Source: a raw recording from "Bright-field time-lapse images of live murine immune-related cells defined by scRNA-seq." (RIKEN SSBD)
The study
The depositors filmed single live mouse cells in bright field (Nikon Ti2-E, 20x objective), then isolated each with an automated cell picker and profiled it by single-cell RNA sequencing, which gave its type. One set covers three cell lines (T cell, leukemia, hematopoietic progenitor); the other covers primary peripheral blood mononuclear cells (CD4+ T, CD8+ T and B cells).

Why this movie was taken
It is one of many recordings pairing a live cell's appearance with its sequenced type; it was not chosen for a particular event. It shows one primary CD4+ T cell. There is no fluorescent marker: grey levels are optical contrast and depend on focus. Single panel, one focal plane, 30 frames, 1 min apart, 0 to 29 min. The field is 32 x 32 µm, enlarged 4x (bicubic) to 0.08 µm per pixel, with fixed contrast and no frames dropped or averaged. Fine detail is limited by the original 0.32 µm pixels. The crop appears to be re-centred on the cell in each frame (inferred), so travel across the dish cannot be read. No treatment, stimulus or control is recorded; medium, temperature and substrate are unknown.

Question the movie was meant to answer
What do the shape, outline and internal contrast of a live CD4+ T cell look like over half an hour, and do they change?

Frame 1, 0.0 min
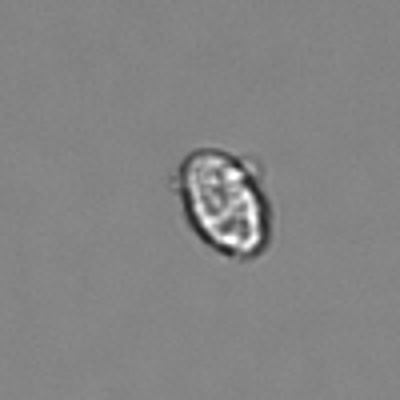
This is one primary mouse CD4+ T cell, a lymphocyte that normally circulates in blood and searches antigen-presenting cells for the peptide–MHC its receptor recognises. Most of a resting T cell is nucleus, wrapped in a thin layer of cytoplasm holding a few mitochondria and a centrosome. Beneath the membrane, an actomyosin cortex sets its shape: even tension rounds the cell, whereas actin-driven protrusion at one end and myosin contraction at the other polarise it for crawling. With no stimulus recorded, the movie probes which of these behaviours the cell shows unprompted over half an hour.

At the start the cell is not rounded. It is a smooth oval of roughly 10 by 6 µm, so its cortex is probably under uneven tension, although an elongated resting shape or one left by handling would look the same. Its sharp, almost continuous refractile boundary suggests an intact membrane. Two faint, small projections, one on each flank near the same end, could be blebs, thin ruffles or attached debris. The patchy interior probably combines chromatin, nuclear edge and organelles, but without a label none can be assigned. One frame cannot show whether the cell is migrating or which end would lead.

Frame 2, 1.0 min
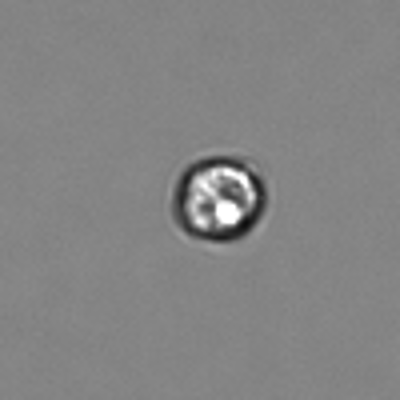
The T cell has rounded up within a minute: the 10 by 6 µm oval is now a near-circle about 7 µm across. Cortical actomyosin tension has probably become more even, or a weak attachment holding the cell elongated has let go, allowing the cortex to pull it toward a sphere. If both shapes are roughly symmetric about their long axis, their volumes are similar, so the cell could have done this without swelling or shrinking. An oval cell simply tipped on end should look about 6 µm wide, so tumbling alone fits less well, although a tilted or flattened cell could still mislead.

The two flank projections are no longer distinct, which would fit retraction or detachment. The thicker dark rim and intense interior spot are expected from a rounder cell acting as a stronger lens, or from a focus shift, so they need not mean organelles moved. This quick change makes a fixed elongated resting shape unlikely.

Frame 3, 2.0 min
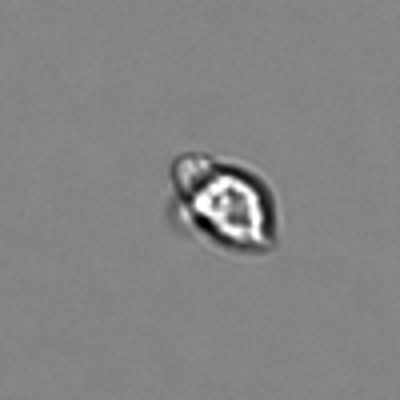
The T cell has broken its symmetry again: within a minute the near-circle has become an asymmetric body about 10 to 11 µm long, with a rounded lobe roughly 3 µm across at one end and a tapered tip at the other. The rounding was therefore transient, and simple release from a stretched shape cannot explain both changes. More likely, actin and myosin are actively remodelling the cortex.

The lobe has a thin rim and weak internal contrast, so it is probably thin cytoplasm, with the nucleus left in the brighter main body. It could be a bleb pushed out by pressure, an actin-filled pseudopod, or a uropod, the knob that trails a crawling lymphocyte. The dark band at its base could be a contractile neck or just the optical edge of the body. A fainter, blurred projection beside the lobe may be a second protrusion out of focus. Without readable travel, neither end can be called the front.

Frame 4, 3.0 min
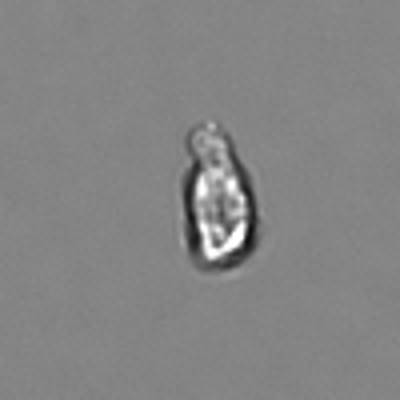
The T cell is polarising further: its body has narrowed from about 7 to 6 µm, the whole cell now spans about 12 µm, and the lobe has merged into a tapered extension. The tapered tip opposite has become blunt and rounded, so the cortex is remodelling at both ends. Myosin tension along the flanks could be squeezing cytoplasm into the extension while actin supports it, but neither is visible here.

The dark band at the lobe's base has gone and textured material now runs without a break from body to lobe. That band was therefore either a neck that relaxed or an optical edge lost as the cell flattened or tilted. If this is the same lobe, its persistence makes a brief bleb less likely, though it still fits either a pseudopod or a uropod. The blurred side projection is no longer evident.

The long axis has also swung by roughly 45°, which could be active turning or passive rotation if the cell is loosely attached.

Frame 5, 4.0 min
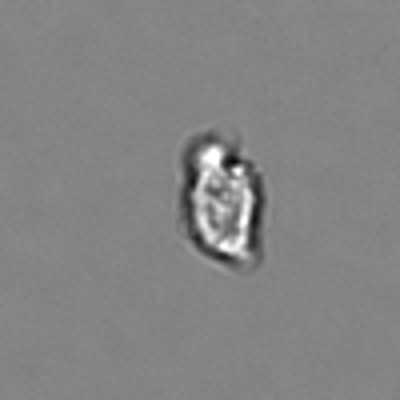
The T cell is reshaping its extension rather than continuing to elongate. The broad, pale lobe has become a compact knob on one side of that end, but the whole cell is only slightly shorter, about 11.5 µm against about 12 µm, so any retraction is modest. Thin cytoplasm has probably been drawn together and thickened by myosin contraction, which would explain why the knob now focuses light strongly, though a lobe lifting out of the focal plane could look similar. A faint, thin margin still lies beside the knob, so part of the pale lobe may remain. A sharp notch separates the knob from a new shoulder of the body, suggesting an uneven local pull or a membrane fold.

The opposite end, blunt at 3.0 min, is now slanted, with a faint, thin-edged corner. This could be a small new protrusion, or a tilted edge. Retraction at one end with possible protrusion at the other would fit a shifting polarity axis, with the knob acting as a uropod, but one interval cannot establish that. The 3.0 min elongation was therefore not the start of steady polarisation.

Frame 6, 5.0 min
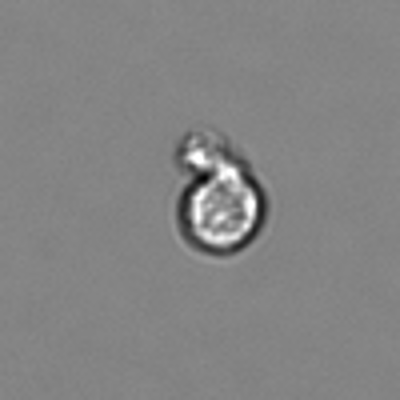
The T cell has separated its shape into two parts: a body rounded to about 7 µm and a 3–4 µm lobe joined by a narrow neck. Cortical tension has probably become nearly even around the body, while the junction stays constricted, perhaps by a local actomyosin band. The bright bridge suggests that cytoplasm still connects the two, so the lobe does not look pinched off.

The slanted corner at the opposite end has gone, giving no support to the 4.0 min idea of a new front there. The lobe now shows a pale, thin-edged part beside its bright spot, so the retraction proposed then did not continue; the lobe has re-spread or tilted into view. The notch now lies on the other flank, which could mean a changed constriction or a rolling cell.

This resembles the "hand-mirror" shape known in lymphocytes, with a trailing uropod, but a pseudopod or large bleb remains possible.

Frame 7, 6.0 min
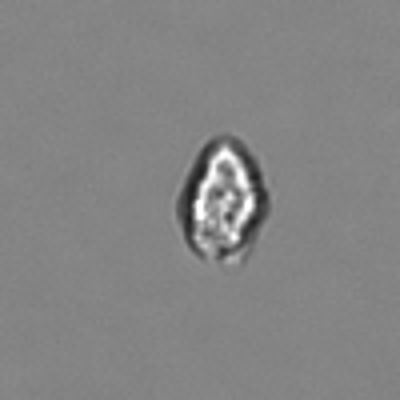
The T cell has abandoned the body-and-lobe form: the neck and the knob beyond it are gone, leaving one compact, tapered body about 10 to 11 µm long and 7 to 8 µm wide. If its orientation held, the constriction relaxed and the lobe's cytoplasm flowed back into the body, leaving a smooth cone where the neck had been. Such quick reabsorption would argue against a stable uropod and weakens the hand-mirror reading.

At the opposite end, the thick refractile rim is now broken, and a thin, pale fringe extends past it. This could be a new actin-driven protrusion, reviving the possibility of a front there that seemed unsupported at 5.0 min. Alternatively, the cell has rolled and the fringe is the old lobe, now partly beneath the body or out of focus; one-minute sampling cannot separate these.

Low-contrast bulges on both flanks may be small ruffles or blebs. The broken rim alone is not evidence of membrane rupture, since thin cytoplasm refracts weakly.

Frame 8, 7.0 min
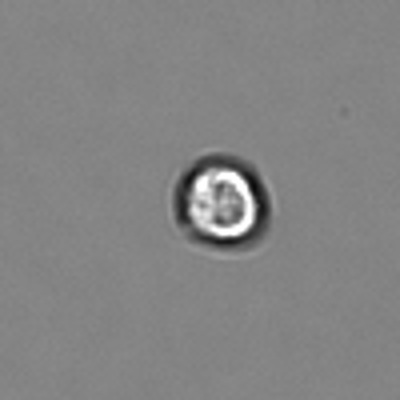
The T cell has rounded up for the second time: the tapered 10 to 11 µm body is now nearly circular, about 7.5 to 8 µm across, with both the cone and the thin fringe at the opposite end gone. The cell has probably reabsorbed its protrusions as cortical tension evened out, so if the fringe was a new front, it lasted too briefly to establish lasting polarity. Unlike at 1.0 min, tipping on end fits about as well, because the 6.0 min cell was already about 7 µm wide.

The refractile rim is again almost continuous, weakening only at one short stretch of the flank, which supports thin cytoplasm rather than rupture as the cause of the earlier break. A grey interior patch, about 2.5 by 4 µm, lies beside a brighter, mottled zone. It is too small to be a T cell's whole nucleus, and lensing by a rounder cell could produce it. Two roundings show that the cell can revisit this shape, not that it cycles regularly.

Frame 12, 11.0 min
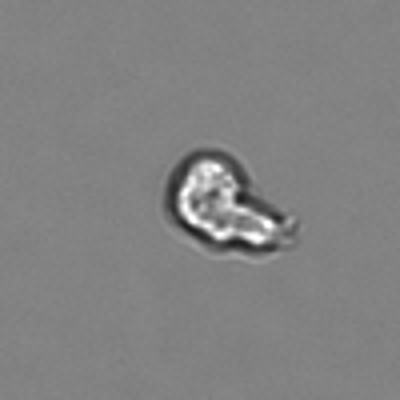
The T cell stays nearly round, about 7 to 8 µm across, until 10.0 min while extending small ruffled projections. By 11.0 min it has stretched to 10–11 µm, with a narrow, roughly 4 to 5 µm arm. A slight gap in the rim at 8.0 min is followed by a pale, ragged fringe on another side at 9.0 min, a smaller one near the first site at 10.0 min, and a fringe at the arm's tip at 11.0 min.

The ragged form suggests thin actin-rich ruffles rather than smooth blebs. They could form and retract at competing sites, or one patch could persist while the cell rolls. Textured cytoplasm fills the arm, so it is more than a thin sheet; flank contraction probably helped push material in. The arm could be a leading pseudopod or a uropod.

The 7.0 min weak rim lies near the 8.0 min gap, so the fringe I called gone may only have shrunk or turned from view.

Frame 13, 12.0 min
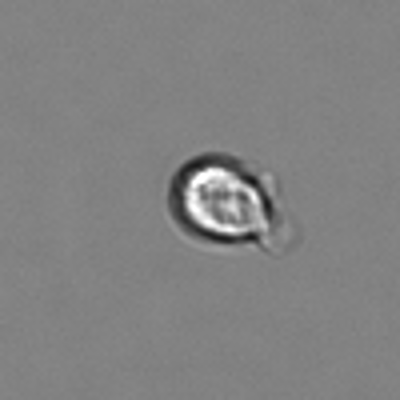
The T cell has taken its thick arm back into the body while keeping, and apparently widening, a thin fringe at that end. The 11.0 min arm and its notch are gone, leaving a smooth egg-shaped body about 8 by 7 µm. A pale veil, at most about 2 µm deep, now runs along roughly 6 µm of its narrower end. Either myosin contraction pulled the arm's cytoplasm back, or the body flowed forward into an anchored arm; re-centring hides which.

The veil is probably a thin actin-supported sheet, and the fine line along one edge could be a fold or taut margin. The fringe's spread on the arm's side favours a leading pseudopod over a uropod, since in other T cells broad, thin sheets typically form at the front. However, membrane left behind by retraction, or a sheet rolled into view, could look similar. The body's refractile rim fades only at the veil's base, where the two probably join.

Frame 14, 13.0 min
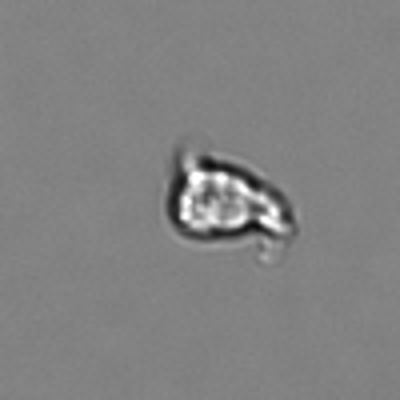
The T cell has elongated again, pushing a thick arm out at the end that carried the veil. It now spans about 10 µm, its body has narrowed from about 7 to 6 µm, and the arm, roughly 3 to 4 µm long, curves over much of the veil's former position. Actin probably extended or anchored the sheet while flank contraction drove cytoplasm into it. Re-forming where the 11.0 min arm had been supports a persistent protrusive site and modestly favours a pseudopod, though a uropod that shortens and lengthens, or a cell that rolled, remains possible.

The veil is reduced to a small ruffled patch, about 2 µm across, beside the arm. A short, pale spike has appeared at one corner of the opposite end, interrupting the refractile rim. It could be a competing protrusion or a tether drawn out as the body pulled away, so polarity is still unsettled. The dark patch at the arm's base may be a fold or a lensing effect rather than an organelle.

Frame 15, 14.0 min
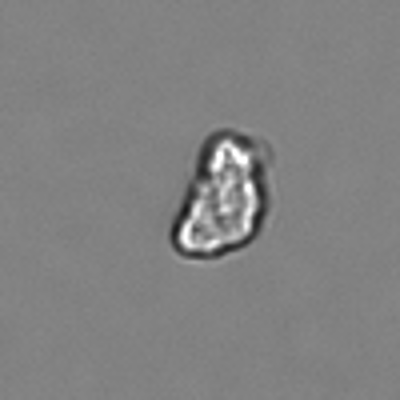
The T cell is still elongated, but it has replaced the body-and-arm form with a wedge about 10 to 11 µm long, roughly 7 µm wide at its broad end and 5 µm at its rounded, narrow end. Cytoplasm has probably flowed into the base of the arm as the constriction there relaxed, turning the arm into a broad lobe.

The long axis now lies nearly at right angles to its 13.0 min direction. A faint fringe, about 1 to 1.5 µm deep, lies beside the narrow end on the same side as the ruffled patch lay beside the arm. That match favours the whole cell turning with the arm still attached. However, the cell could instead have absorbed the arm and built a new lobe from the spike's corner, reorganising its actin and myosin around a new axis.

The spike is no longer distinct, so it was short-lived or became part of another protrusion. The broader outline and more even interior suggest some flattening, though a focus change could contribute.

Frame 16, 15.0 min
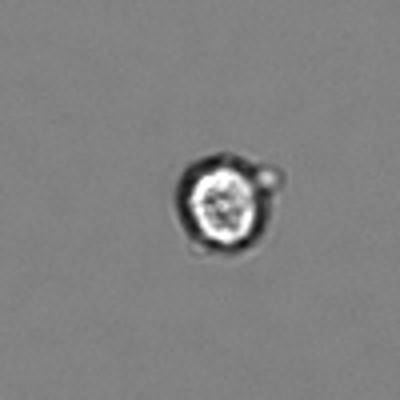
The T cell has rounded up for a third time: the 10 to 11 µm wedge is now a nearly circular body about 7.5 by 8 µm, so neither explanation for the wedge led to a lasting polarised shape. Its narrow lobe has probably been drawn back as cortical tension evened out and adhesion, if there was any, weakened. The thicker refractile rim and slightly smaller outline fit a taller, rounder cell that has reversed the flattening suggested at 14.0 min, though focus or partial tipping could contribute.

The rounding is incomplete. A smooth knob about 2 µm across now projects near where the faint fringe lay, suggesting a link between them. Contraction may have forced cytoplasm into a bleb where the cortex was weak, or the thin sheet may have gathered into a bead; an attached vesicle is also possible. A much fainter bump, nearly opposite, could be a remnant left as the wedge's broad corner withdrew.

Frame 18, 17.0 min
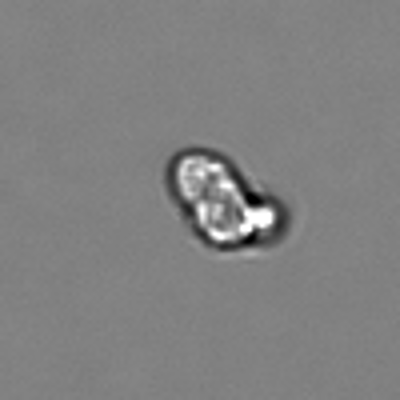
The T cell has left its third rounding and polarised again. By 16.0 min it is a pear about 7 µm wide, tapering to a ragged, thin fringe with a faint appendage beyond. By 17.0 min it spans about 11 µm, its body has narrowed to 5–6 µm, and a compact knob about 3 µm across sits beside one end. Flank contraction probably squeezed the body longer while the fringe was gathered into the knob, though the knob could be a new bleb.

The 15.0 min knob is not distinct at 16.0 min, so it was reabsorbed, lost or turned from view. The fringe formed near the faint bump, which may have been an early protrusion rather than the remnant I suggested.

A shallow notch midway along one flank could mark a local actomyosin constriction, perhaps with the nucleus deforming beneath it, or a membrane fold. The compact knob opposite a smooth, rounded end revives the uropod reading, but the missing travel still prevents naming a front.

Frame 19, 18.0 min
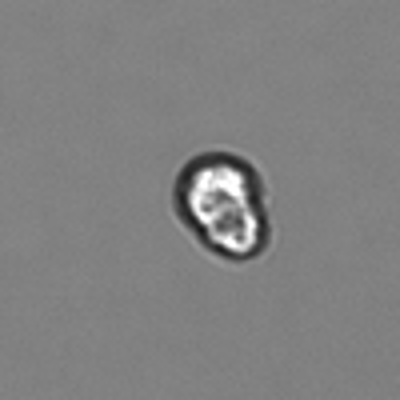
The T cell has taken back its compact knob, shortening from about 11 to 9–9.5 µm and leaving a smooth pear. The end far from the knob has widened from 5–6 to about 7 µm, while the end that carried it narrows to about 5 µm. Contraction at the knob end probably drove its cytoplasm back through the body and swelled the far end. Alternatively, the knob broadened into the narrow lobe, or rolled above or below the body.

Loss within a minute weakens the uropod reading revived at 17.0 min and fits a short-lived bleb or gathered protrusion at least as well. The cell now tapers from its broad to its narrow end without a narrower middle. The bright interior is pinched by only about 0.3 µm on each side, close to the finest detail recorded, and the outer edge is indented on one flank alone. A local actomyosin constriction is therefore possible but poorly supported; a membrane fold or uneven lensing would look the same. The grey interior patches cannot identify the nucleus.

The unbroken, thicker rim shows no thin fringe and suggests a taller cell, though focus may contribute. Unlike the earlier roundings, some elongation survives this retraction.

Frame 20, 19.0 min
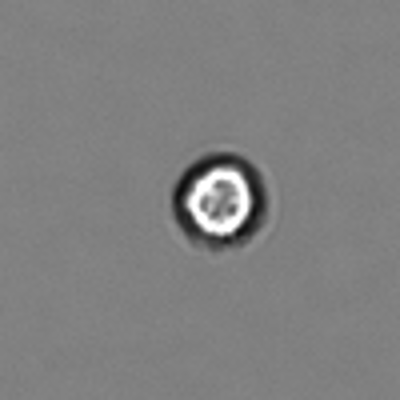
The T cell has completed its fourth rounding: the 9–9.5 µm pear is now nearly circular, about 7.5 to 8 µm across, with the narrow lobe gone. The surviving elongation I noted at 18.0 min was therefore only a stage in a stepwise retraction. Cortical tension has probably evened out, letting the lobe's cytoplasm return to the body. However, the pear's broad end was already about 7 µm wide, so tipping on end could give a similar view. The stronger bright ring fits a taller cell in either case, and its lensing makes the central grey patches unreliable as organelles.

A pale, ragged fringe about 1 µm deep now softens the rim on the side where the narrow end had been. It could be membrane left by the retracting lobe or a new actin-rich ruffle. Earlier fringes do not tell which: the 12.0 min veil lay where an arm appeared at 13.0 min, but the 10.0 min fringe lay on a different flank from the 11.0 min arm, so a fringe need not mark where the cell will extend.

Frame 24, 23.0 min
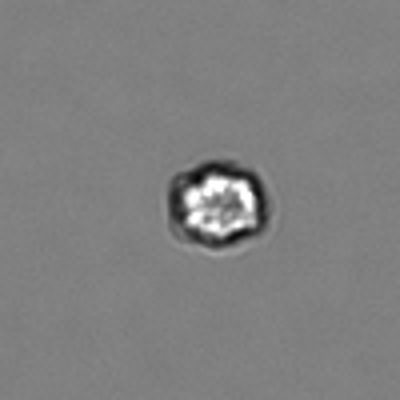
The T cell holds its fourth rounding for about two minutes, then begins to break symmetry without yet elongating. The 19.0 min fringe is gone by 20.0 min, leaving a smooth circle about 8 µm across, so that fringe was a retraction remnant or a ruffle that failed to establish a front. A faint spike on another flank at 21.0 min is equally brief.

By 22.0 min the outline is angular, with a small knob at one corner. By 23.0 min the cell is scalloped, about 8 by 7 µm, and a thin margin roughly 1 µm deep lies along the side next to the knob's site. The cortex is probably under uneven tension, bulging where it is weaker or where actin pushes and indenting between. The margin could be a spreading ruffle that began at the knob, shallow blebs, or a sheet rolled into view. The thinner rim fits some flattening, though focus may contribute. As at 8.0 to 10.0 min, small protrusions appear at changing sites around a nearly round body, so polarity remains unsettled.

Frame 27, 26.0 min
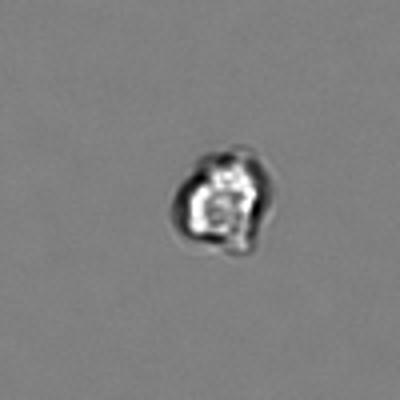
The T cell goes on testing small protrusions around a nearly round body, then pushes cytoplasm out at two nearly opposite sites. By 24.0 min the body is about 7.5 µm across and the 23.0 min margin is gone, but the outline has not smoothed: the refractile rim is broken into short segments and the bright interior is scalloped. A ragged fringe about 1 µm deep lies on one side, and a faint bump fills a gap in the rim on another flank, so the cortex gives way at two sites at once. By 25.0 min the fringe has been replaced by a faint bump further round the edge, while the flank that carried the first bump forms a blunt corner, perhaps the same outgrowth filling with cytoplasm. Patches could be forming and collapsing separately, or some could be shifting as the cell rolls.

By 26.0 min the cell is about 8.5 µm long. The flank with the corner is smooth again. A stubby projection roughly 2 µm wide breaks the rim at one end, and a broader, shouldered lobe with a thin fringe occupies the other. Bright, textured material continues into both, so they are probably more than thin ruffles: actin or cortical pressure is pushing cytoplasm outward. Two simultaneous outgrowths suggest competing sites rather than a settled front, though one could be an early uropod.

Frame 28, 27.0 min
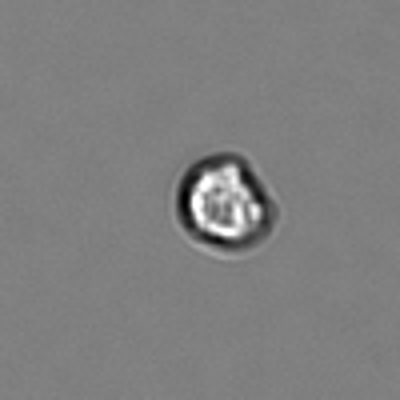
The T cell has drawn both opposing outgrowths back into its body, so neither the stubby projection nor the shouldered, fringed lobe of 26.0 min became a lasting front or uropod. The body is now a compact, rounded D about 8 µm long by 7 µm across. Its refractile rim is again continuous, weakening only over the remaining bulge, which fits a smoother, taller cell, though focus may contribute. Cortical actomyosin has probably pulled the cytoplasm back in.

The retraction is incomplete. A blunt, low-contrast bulge less than 1 µm deep remains at one corner, and the cortex runs nearly straight for about 4 µm from it to the rounded end near the former lobe. This flank could be under tension between two residual bulges, or could be a tilted face. The bulge lies roughly 50° around the outline from the stubby projection, so it could be that projection shortened as the cell turned. It also lies on the flank that carried a faint bump at 24.0 min and a corner at 25.0 min. If the cell has not turned, the same weak patch of cortex may have given way again, although that flank was smooth at 26.0 min. The bright spot just inside it may be lensing rather than an organelle.

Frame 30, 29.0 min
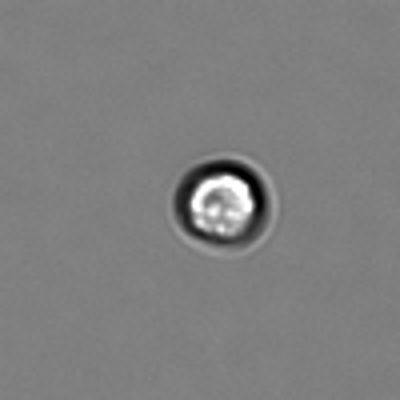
The T cell ends the movie by finishing its retraction. By 28.0 min the corner bulge and straight flank are gone, leaving a slightly angular body, and by 29.0 min it is smooth and nearly circular, about 7.5 by 7 µm. Cortical actomyosin tension has probably evened out, so the straight flank was a passing state. Tilting or rolling could have hidden a small bulge. The unbroken rim gives no sign of a ruptured cell. It is much darker on one side than on the opposite side, which could mean a tilted cell or one thicker there, or an optical asymmetry, so it does not show a simple gain in height; the rearranged interior spots may be lensing.

Over half an hour, the cell repeatedly alternated between near-circles and 10–12 µm elongated forms within one to a few minutes. Since 19.0 min, however, it has made only small protrusions and stayed within about 8.5 µm. Weaker adhesion, lower contractility or changing culture conditions could explain this, as could chance, since it also stayed nearly round from 7.0 to 10.0 min. No front or uropod lasted long enough to identify, and migration remains unreadable.

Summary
A resting CD4+ T cell is mostly nucleus, enclosed by an actomyosin cortex. Even cortical tension rounds it, while local actin protrusion, pressure and contraction break its symmetry. In other T cells these forces drive crawling; none was labelled here.

The cell began as an oval of about 10 by 6 µm and was nearly round, about 7 µm across, by 1.0 min. It extended a lobe at 2.0–4.0 min, formed a body and lobe joined by a neck at 5.0 min, and was round again at 7.0 min. After small ruffles it sent out arms at 11.0 and 13.0 min, became a wedge at 14.0 min and rounded at 15.0 min. It elongated again by 17.0 min, retracted through a smooth pear at 18.0 min and was nearly round by 19.0 min. From then on it made only short-lived fringes and bumps, including two opposing outgrowths at 26.0 min, and ended smooth and nearly circular, about 7.5 by 7 µm. Cortical remodelling probably drove these changes, with rolling or tilting contributing.

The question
Partly answered. Shape and outline clearly change: the cell is oval at 0.0 min, necked at 5.0, armed with a ragged patch at 13.0, pear-shaped at 18.0 and nearly round at 29.0. Changes took a minute or a few, and no elongated form lasted, whereas near-round forms persisted for several minutes. Similar brief polarisation is known: serum polarises a minority of human naive T cells, many for only minutes and without net displacement (PMC10562802). No stimulus is recorded here, so that is only a comparison. The refractile rim stayed mostly continuous, fading where thin fringes joined the body. Internal contrast followed shape, with more of the interior bright when the cell was round and patchier grey when it was elongated. This is expected from lensing, and focus also matters, so it cannot be read as organelle movement. The movie cannot show travel or a lasting front. In recordings of three other CD4+ T cells from the same set, two also elongated beyond 10 µm and rounded again, and one stayed under 10 µm.

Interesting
1. Thin fringes and thick outgrowths are only loosely linked. The 12.0 min veil lay where an arm formed at 13.0 min, and the 16.0 min fringe lay at the end that may have carried the 17.0 min knob. However, the 9.0 and 10.0 min fringes lay on other flanks from the 11.0 min arm, and those at 19.0 and 24.0 min collapsed. They may be actin ruffles that only sometimes recruit cytoplasm, though rolling could hide a shared site. Confidence: high that fringes and arms both occur, low for a link. Test: image F-actin and membrane in 3D every few seconds, with and without Arp2/3 inhibition; lowering Arp3 in primary T cells disrupts lamellipodia and favours blebs (PMC7028084).

2. The neck at 5.0 min suggests a temporary cortical constriction. The pinch at 18.0 min is only about 0.3 µm deep, near the limit of detail, and adds little. Whether the nucleus is squeezed is unknown. Confidence: low, because folding or tilting could look similar. Test: label myosin and DNA, and inhibit ROCK or myosin II.

3. Large elongations were not seen after 19.0 min. The cell may have lost adhesion or contractility, responded to its surroundings, or simply paused by chance. Another CD4+ T cell in the set elongated as late as 23 min, so quieting is not general. Confidence: high for the observation, low for the cause. Test: film many cells for longer at controlled temperature on ICAM-1 or non-adhesive substrates, with viability and calcium reporters.

